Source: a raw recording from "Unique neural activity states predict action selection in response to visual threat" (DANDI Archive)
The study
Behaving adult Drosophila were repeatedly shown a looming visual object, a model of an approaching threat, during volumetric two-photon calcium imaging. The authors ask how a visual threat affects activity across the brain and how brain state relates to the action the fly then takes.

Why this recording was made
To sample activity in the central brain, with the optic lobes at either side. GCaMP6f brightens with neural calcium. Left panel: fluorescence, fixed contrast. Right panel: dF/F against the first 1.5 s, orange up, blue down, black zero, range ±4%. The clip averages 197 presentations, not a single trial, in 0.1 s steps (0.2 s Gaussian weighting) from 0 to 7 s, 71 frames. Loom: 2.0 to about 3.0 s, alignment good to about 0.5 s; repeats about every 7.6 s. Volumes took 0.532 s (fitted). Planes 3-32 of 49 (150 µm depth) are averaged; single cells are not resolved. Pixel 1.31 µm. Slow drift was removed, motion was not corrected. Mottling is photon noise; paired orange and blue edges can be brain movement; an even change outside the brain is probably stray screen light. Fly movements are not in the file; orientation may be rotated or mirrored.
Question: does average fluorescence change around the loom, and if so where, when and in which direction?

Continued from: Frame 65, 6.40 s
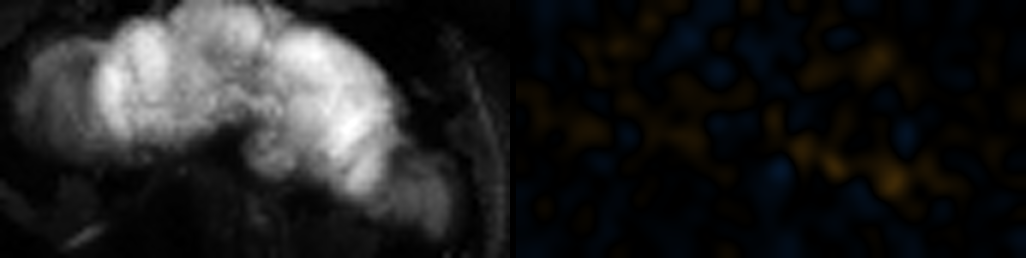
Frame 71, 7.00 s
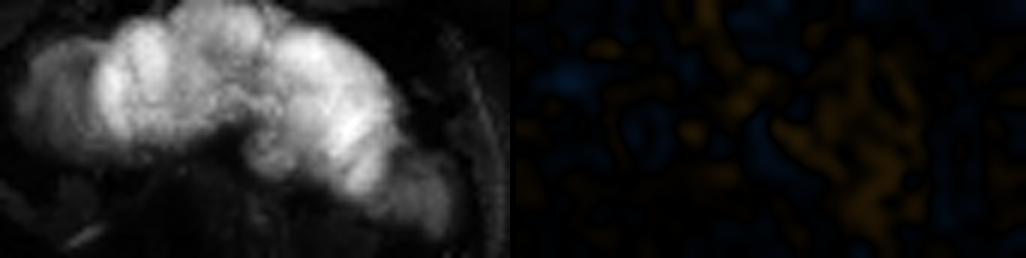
The brain ends the record close to its between-threat baseline, with no second visual response; by the average spacing, the next loom is still about 2.6 s away. In the second hemisphere, the patch at the former focus dims from about 6.6 s, while weak excess spreads evenly through the interior and links up by 6.9 s. This could be a slight shared rise in activity, but it stays far below the loom peak, slips past the tissue edge and leaves the adjoining optic lobe flat or slightly negative, so visual drive is unlikely and small displacement or noise remains possible. The first hemisphere stays mixed, with faint loss in its optic lobe.

Across the whole average, then, the one convincing neural change is the loom-locked rise: both lateral central brains, strongest in the second hemisphere's focus, optic lobe and central domain, climbing from about 2.5 s, peaking together near 3.0 s and mostly cleared by 3.8 s. The even dimming around the brain during the loom is probably lost screen light, and the later weak deficits and rims do not establish inhibition.

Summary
An expanding object drives motion- and expansion-sensitive neurons in the fly's optic lobes. In other work, lobula columnar neurons project to optic glomeruli in the ventrolateral central brain, and some of them respond to looming (PMC5293491); LC4 and LPLC2 supply same-side visual input to the giant fibre, an escape neuron (PMC10263144). GCaMP6f reports the pooled calcium of these and all other labelled cells, so individual types cannot be identified here.

Until 2.0 s the brain stayed near baseline, with a weak sag of about 0.2% developing from 1.2 to 1.6 s. Calcium signal then rose in both lateral central brains, forming a paired pattern by 2.6 s. Both sides climbed with similar timing, but the second had the stronger focus, between its optic lobe and a broader central domain. The focus passed the +4% display ceiling by 2.8 s, and unclipped fluorescence puts its peak at about 9%. The main responsive regions peaked together near 3.0 s and then faded quickly, with little left by 3.8 s. The surroundings dimmed evenly by about 3.5%, deepest at 2.9 s, probably because the object cut stray screen light. Weak interior deficits and an outer-rim excess followed, partly matching a brain shift of only 0.1 to 0.2 µm, before a near-baseline end at 7.0 s.

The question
Yes: average fluorescence increases around the loom. The rise emerges at about 2.4 to 2.6 s, peaks near the end of expansion and is mostly gone by 3.8 s. It occupies both lateral central brains, strongest in one hemisphere's border focus, adjoining optic lobe and central domain. The frames at 2.6 and 3.2 s show it against 0 s; 4.1 and 7.0 s show its loss. Stray light does not explain it, since the surroundings fall while the neuropils rise.

The movie answers clearly that a transient increase occurs in this fly, but only partly where and when. Depth averaging and coarse timing hide cell types and latency order, and fly movement is unknown. Later decreases are not established as neural.

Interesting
1. The response is bilateral but uneven, with total gain about 1.5 times larger in one hemisphere and a compact focus at that optic lobe's border. It could be a glomerulus receiving input from the eye facing the object. I am fairly sure of the asymmetry, and four other flies in the set also respond more on one side, by about 1.6- to 12-fold. The cause is unsure, since planes may sample the sides unequally and pictures may be mirrored. Looming from the opposite side, with LC4- or LPLC2-specific GCaMP, would test this.

2. Lobe, focus and central domain peak together and fade at similar rates, each losing about a third per 0.1 s from 3.2 to 3.4 s. There is little sign of activity outlasting visual drive in the central domain. Moderate confidence: indicator kinetics and smoothing could impose a shared decay, and averaging could hide prolonged activity on some trials. Faster volumes, single-trial analysis and paired behaviour would help.

3. Weak deficit spreads through both interiors after 3.8 s, conceivably inhibition or an undershoot. Low confidence: opposed rims suggest displacement, tilt or depth change could mimic loss, and the brain-wide deficit ranges from almost none to about 0.4% in the other flies. Three-dimensional motion correction with a calcium-insensitive red reference would separate these; if the deficit survives, silencing candidate inhibitory neurons could test its source.

